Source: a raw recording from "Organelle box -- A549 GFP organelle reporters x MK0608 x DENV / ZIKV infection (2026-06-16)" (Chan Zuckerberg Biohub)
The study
Live A549 human lung adenocarcinoma cells, each well with one GFP organelle marker and one mCherry virus reporter, are imaged with or without dengue or Zika virus, and with MK-0608 (an inhibitor of viral genome replication) or its solvent DMSO.

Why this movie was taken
It is one field of nine from well B6, uninfected cells with 30 uM MK-0608, a drug-only control for the Zika-infected wells. Top left: GFP-tagged G3BP1, a stress granule marker (maximum projection, possibly not the cells' whole depth). Top right: label-free phase, one plane. Bottom left: mCherry pAL17, a Zika translocation sensor; from general knowledge, such sensors are anchored in the endoplasmic reticulum and enter the nucleus when cut by viral protease. Bottom right: merge, GFP green, mCherry magenta. Only 4 frames, at 0, 6, 12 and 18 h after the first; cells can move, divide or detach unseen between them. Spinning-disk confocal, 0.353 µm per pixel; fluorescence reduced in size, gamma 0.7, fixed contrast, brightest parts can saturate. No correction for bleaching, drift or focus. When the drug was added is not stated.

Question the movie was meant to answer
In uninfected cells given MK-0608, how are G3BP1 and the sensor distributed, and do they, or cell number and shape, change over 18 h?

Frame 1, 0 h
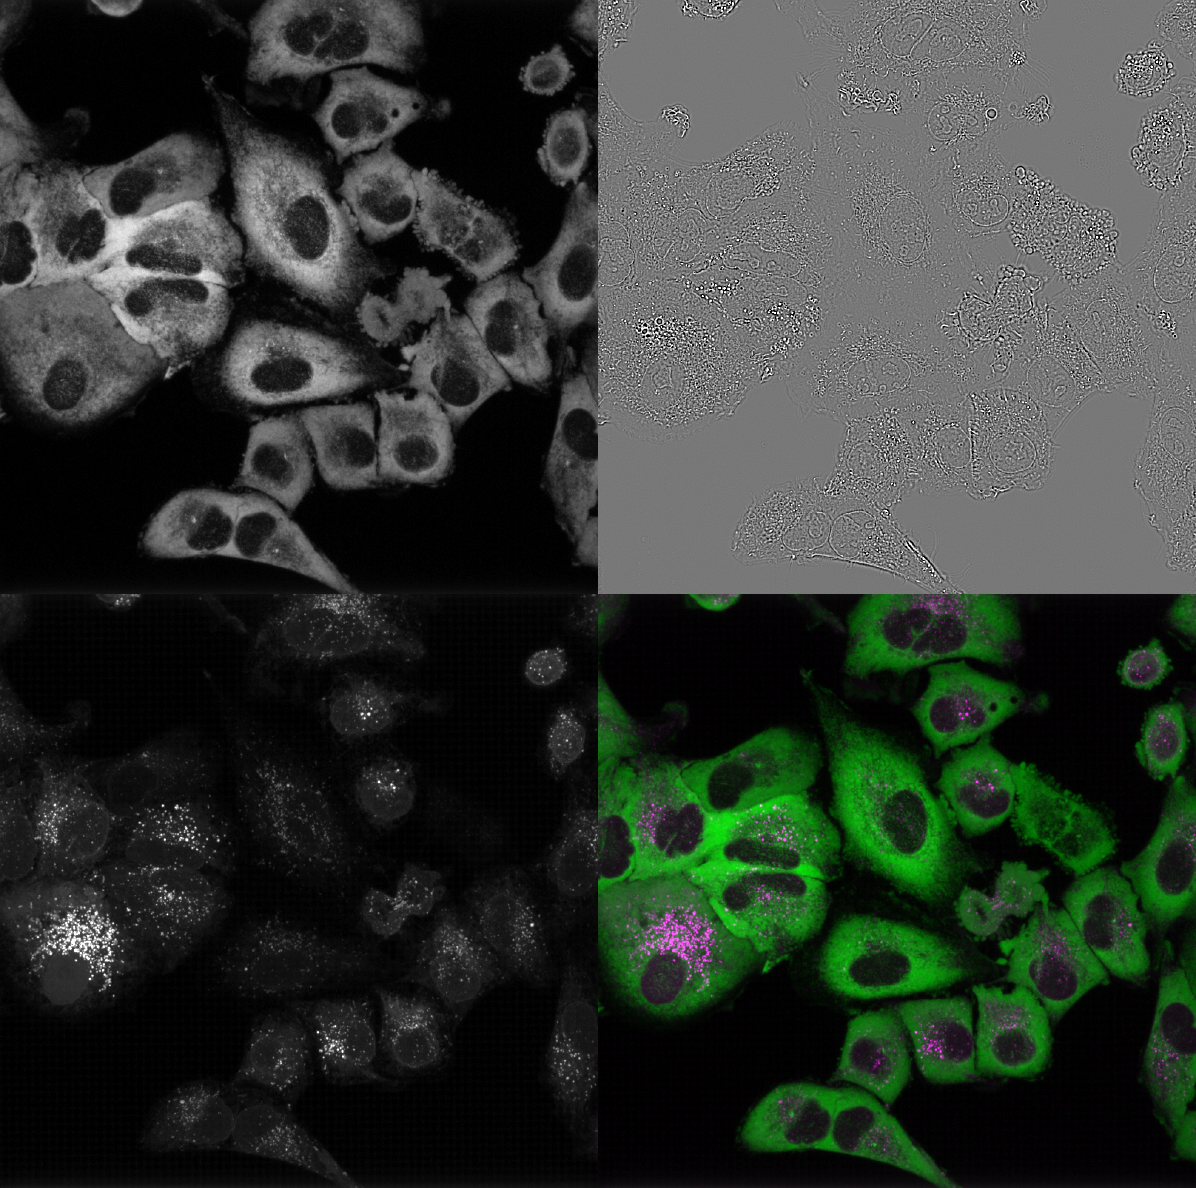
These A549 cells carry two reporters of events that infection could trigger. G3BP1 is an RNA-binding protein that stays dispersed in the cytoplasm until stalled translation releases mRNAs, around which it condenses into stress granules. The pAL17 sensor should stay anchored in the endoplasmic reticulum, and viral protease would release its mCherry into the nucleus. MK-0608, a nucleoside analogue, blocks viral RNA synthesis; with no virus here, the well tests whether the drug alone disturbs the reporters or the cells.

At this point most cells look unstressed: G3BP1 fills the cytoplasm and is largely excluded from nuclei, with only a few small brighter specks and no field of stress granules. Its level varies between cells, probably from unequal expression or thickness. The sensor appears mainly as puncta clustered beside nuclei, densest in one large, spread cell, over a faint haze and nuclear rims that fit the reticulum. The puncta may be mCherry accumulated in lysosomes, since mCherry resists acid and degradation, but no lysosome marker tests this. Nuclei hold a diffuse signal about 0.8 of that just around them, so the uninfected baseline is not zero.

The cells are dividing: two rounded halves joined by a waist, with sensor puncta lined up through it and no open interphase nucleus, are probably a cell in cytokinesis. The larger blebbed body beside it is two cells sharing a membrane, perhaps new daughters respreading. A few other small cells have blebbed edges and may be stressed. Several nuclei are already notched, C-shaped or folded. Without knowing when the drug was added, I cannot attribute these shapes to it.

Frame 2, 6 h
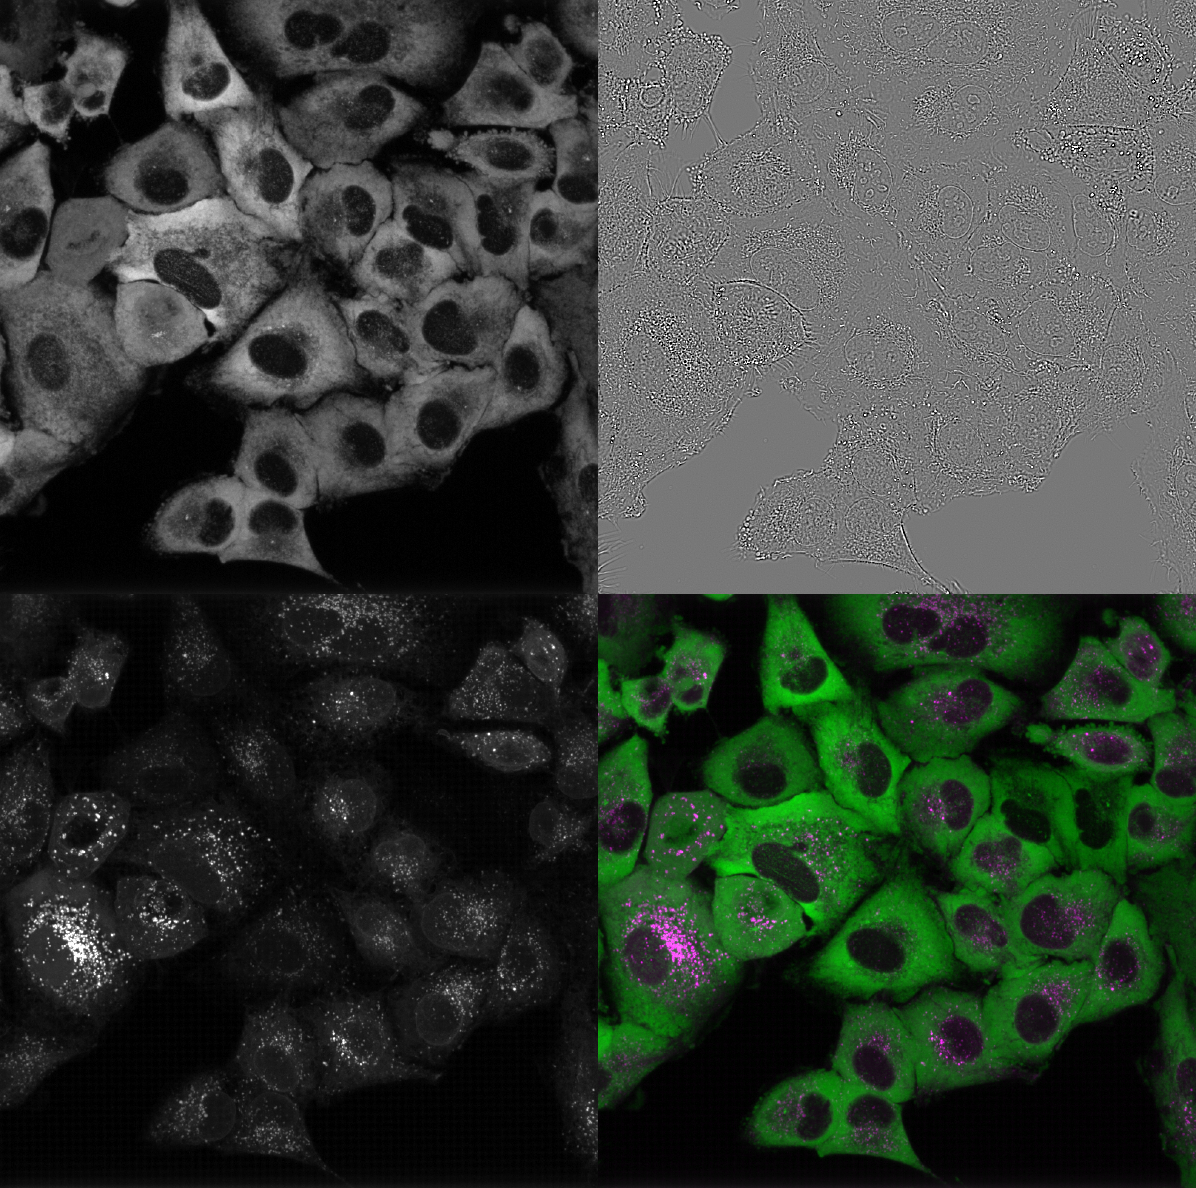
These cells are still dividing and spreading under MK-0608. Two neighbours of the sensor-rich cell are probably in mitosis: neither has a dark nucleus, G3BP1 extends through the cell centre, and sensor puncta surround a central clear zone, as expected when the nuclear envelope breaks down and vesicles are kept out of the spindle and chromosomes. In one, a thin G3BP1-poor band crosses the centre, where metaphase chromosomes would lie; no DNA label confirms this. The other holds a small bright G3BP1 focus off its centre.

The earlier divisions appear to have finished. Two adjacent flat cells, both nearly free of sensor like the blebbed pair, now lie in its place, each with a notched nucleus, so they are probably daughters that have respread. Flat interphase cells also occupy the area of the dumbbell, though six hours is too long to be sure of either identity. The field is more crowded and gaps have closed, through division, migration into view, spreading, or all three.

G3BP1 remains diffuse in interphase cells, many with a single small speck beside the nucleus and none with a field of stress granules. The sensor stays mainly in perinuclear puncta, with faint nuclear signal and no shift into nuclei.

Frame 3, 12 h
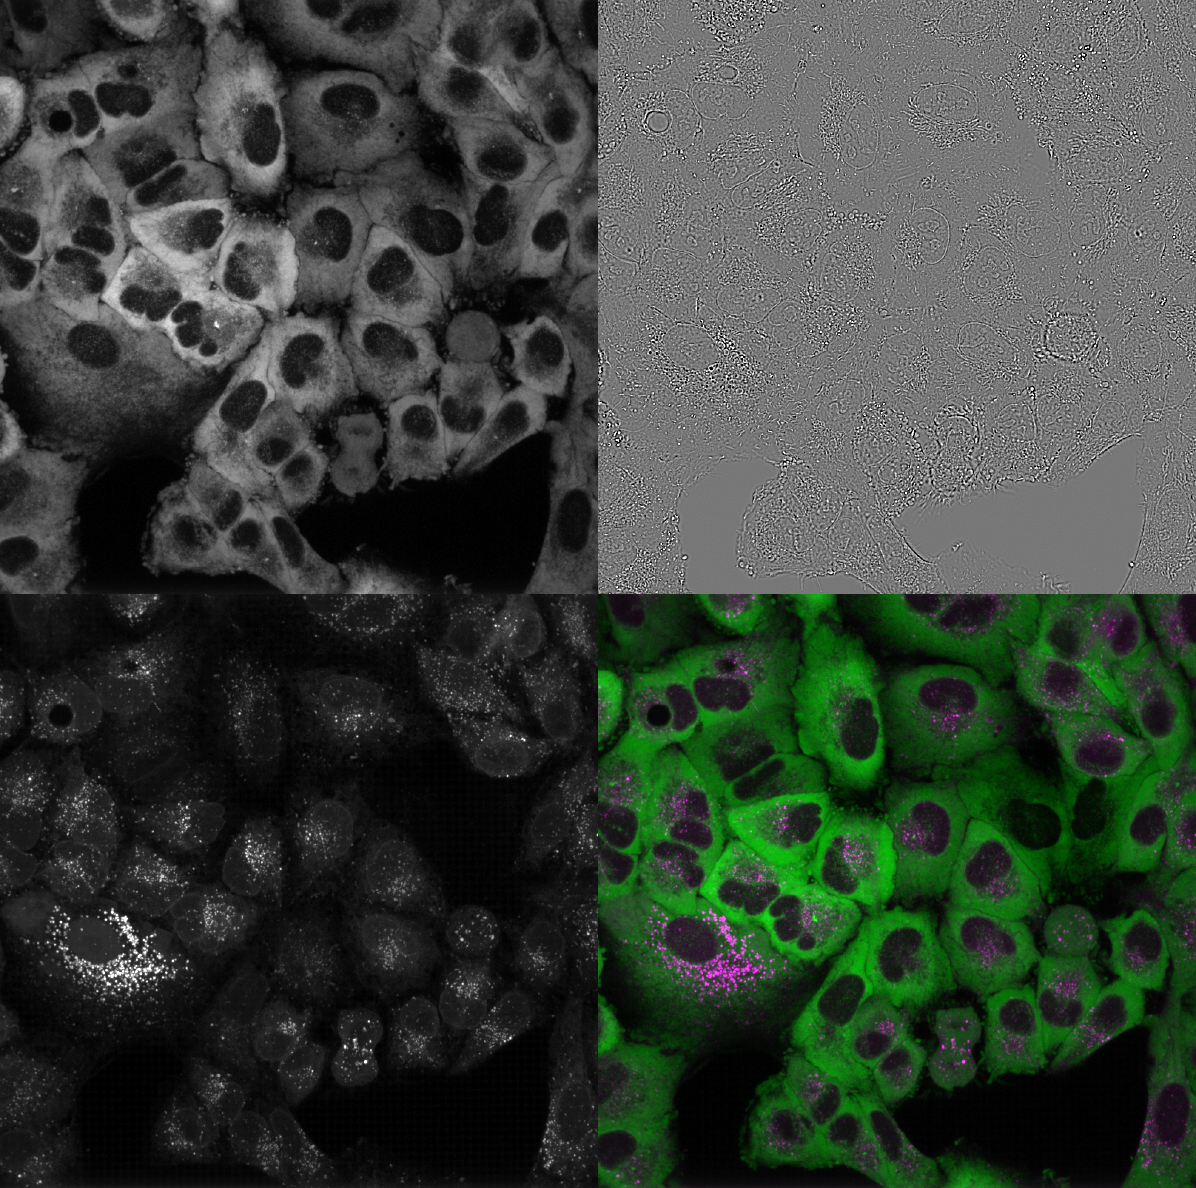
These uninfected cells are completing divisions under MK-0608, so the drug is not stopping division. At the colony's lower edge one cell is in cytokinesis, pinched into a dumbbell with sensor puncta in both halves and near the waist, and a G3BP1-poor band in each half where separated chromosomes would lie. A rounded cell nearby, with uniform G3BP1, scattered puncta and no visible nucleus, is probably in mitosis. The two probable mitotic cells from 6 h are no longer rounded, and smaller interphase cells crowd their area, fitting completed division, though migration could contribute. The pair at the bottom has become a cluster with four nuclei, probably their daughters.

The brightest G3BP1 cells have gone from two, one of them probably the mitotic neighbour, to four, as expected if each divided once. Most of the four, and a neighbour where the other mitotic cell stood, have notched or lobed nuclei. Such shapes were present at 0 h, so they are not new, and envelope reassembly after division is a possible cause. One lobed cell holds a bright G3BP1 focus beside its nucleus, like the one in the mitotic cell at 6 h and perhaps inherited from it. Elsewhere G3BP1 stays diffuse apart from occasional specks. The sensor-rich cell's puncta now spread farther around its nucleus, but the sensor shows no nuclear shift.

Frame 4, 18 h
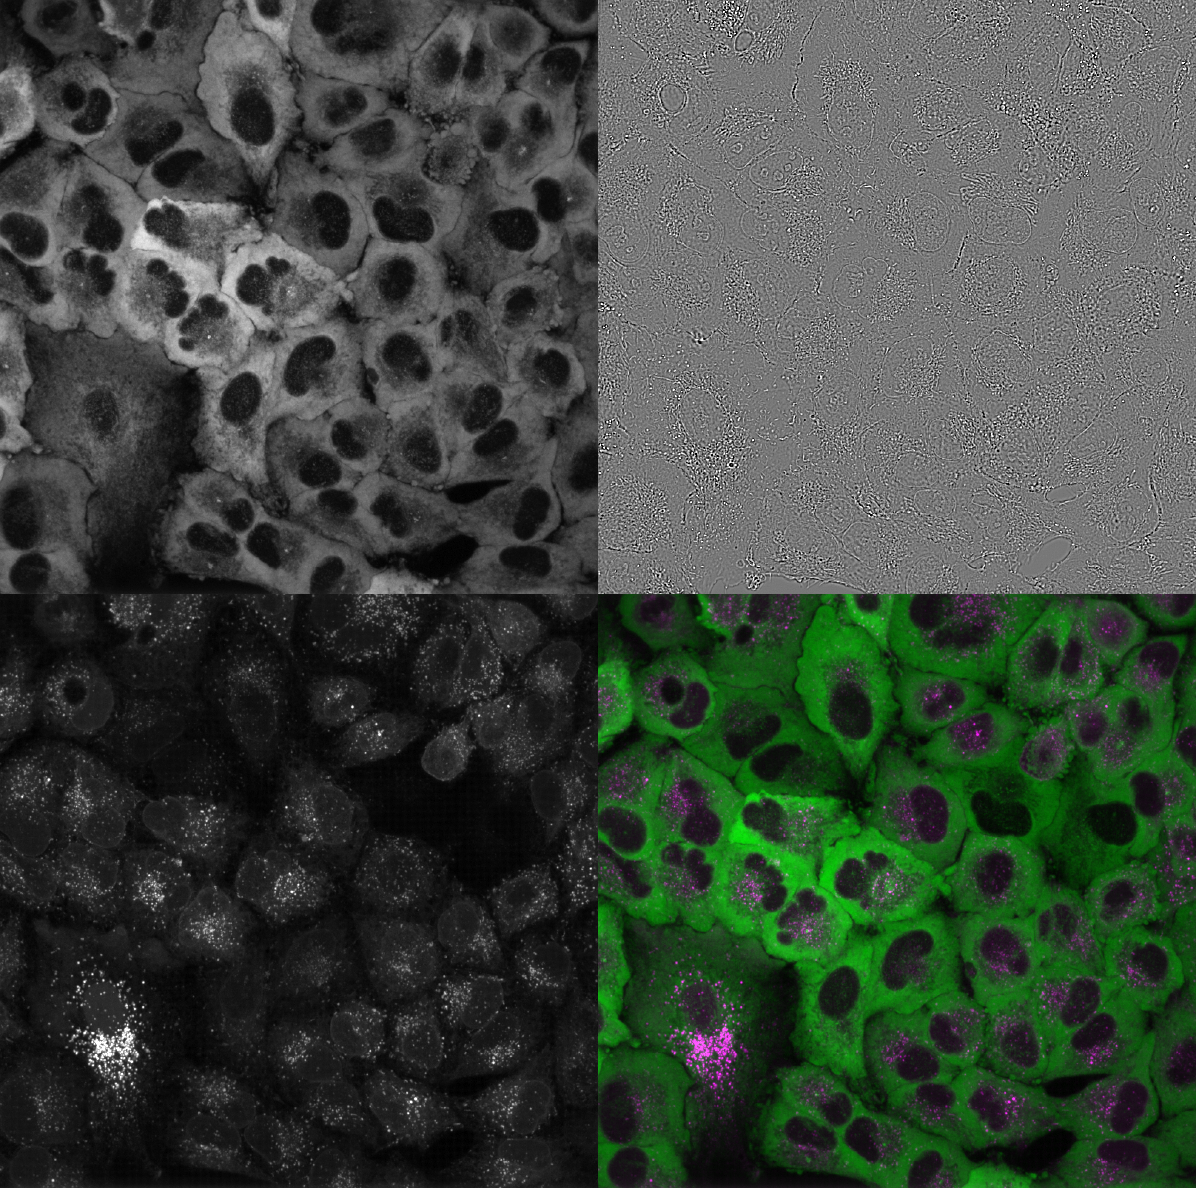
These uninfected cells have kept proliferating under MK-0608 and almost close the layer, leaving two slits where there was open space. The cell in cytokinesis and its rounded neighbour are gone, and flat interphase cells, some with closely paired nuclei, fill their area, fitting completed division. One small, blebbed cell near the top has only a dim, poorly defined nucleus, so it may be dividing or detaching.

The four adjacent G3BP1-rich cells, and at least one neighbour, now have nuclei divided into several lobes that curve around sensor puncta. The lobes look more numerous than at 12 h in some, but as a group the nuclei are not clearly more indented, so this is mainly a shape that persists in interphase. Their similar brightness suggests a clone. Solvent-treated uninfected cells in this experiment show the same kind of lobed nuclei, so the shape does not need the drug.

The G3BP1 focus at 12 h has shrunk to a single speck beside the same lobed nucleus, and a few other cells hold similar juxtanuclear foci, but no field of stress granules appeared. The sensor-rich cell's puncta have regathered into a compact cluster, now on roughly the opposite side of the nucleus from 0 h, probably by microtubule transport, nuclear movement or both. The sensor still shows no nuclear shift.

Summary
G3BP1 would condense around mRNAs released by stalled translation, while viral protease would cut the sensor and free its mCherry to enter nuclei. Neither response occurs in these uninfected cells at the four times seen. G3BP1 stays mostly diffuse in the cytoplasm, with occasional specks and a few brighter single foci at 6, 12 and 18 h. The sensor remains mainly in perinuclear puncta, possibly lysosomal, over a faint reticular and nuclear baseline.

The cells themselves change. At 0 h they are sparse, one is probably in cytokinesis, and a blebbed pair may be new daughters. At 6 h two probable mitotic cells exclude sensor puncta from their centres. At 12 h one cell is in cytokinesis, and by 18 h flat cells nearly close the layer. Division, migration and spreading probably all contribute.

Notched or folded nuclei are present from 0 h. A G3BP1-rich group of four, probably daughters of two bright cells, has conspicuously lobed nuclei at 12 and 18 h.

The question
This movie largely answers the question for this field. G3BP1 is diffuse without stress granules in all four frames, and the sensor is punctate, its nuclear signal holding at 0.7 to 0.8 of the perinuclear level. Infected, solvent-treated cells show that both reporters can respond: by 12 to 18 h they have many G3BP1 granules, and the sensor ratio rises to about 1.2, then 1.5. Brief granules could be missed between frames. Visible nuclei roughly double, from about 30 to 60, and cell cover rises from about half to nine-tenths. Divisions show that cycling continues, though migration prevents a growth rate. Shape changes mainly through crowding. Lobed nuclei are also common in the two solvent-treated fields checked, and a rough outline measure flags about half of nuclei in both conditions at 18 h, so the drug is not needed for them. One well per condition and an unknown drug-addition time cannot exclude mild toxicity.

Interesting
First, lobed nuclei curve around sensor puncta in adjacent G3BP1-rich cells, probably sisters. Faulty envelope reassembly at telophase lobes nuclei in other cells [PMC4350100], and perinuclear vimentin deforms them in A549 cells during TGF-beta-induced transition [PMC11647624]; either could act here. I am confident of the shape but not the cause. Frequent imaging with DNA, lamin, vimentin and tubulin labels would test it.

Second, the large sensor-rich cell shows no sign of division while neighbours multiply. Its puncta spread by 12 h, then regather by 18 h on roughly the opposite side of the nucleus from 0 h. A similar puncta-filled, binucleate cell in solvent means the drug is not required. It could be senescent or polyploid with overloaded lysosomes. The rearrangement is clear, but arrest is a guess. DNA content, senescence markers, LAMP1 and nocodazole would help.

Third, one cell near the upper edge at 12 and 18 h, probably the same one, contains a round space nearly 10 µm wide that excludes both reporters beside an indented nucleus, and phase shows a ring there. A ring with a sensor-poor centre in a small cell there at 6 h may be its earlier form. It may be a large vacuole or an engulfed, reporter-negative cell. The space is clear, its identity is not. Membrane and DNA dyes with LAMP1 in z-stacks would distinguish these.

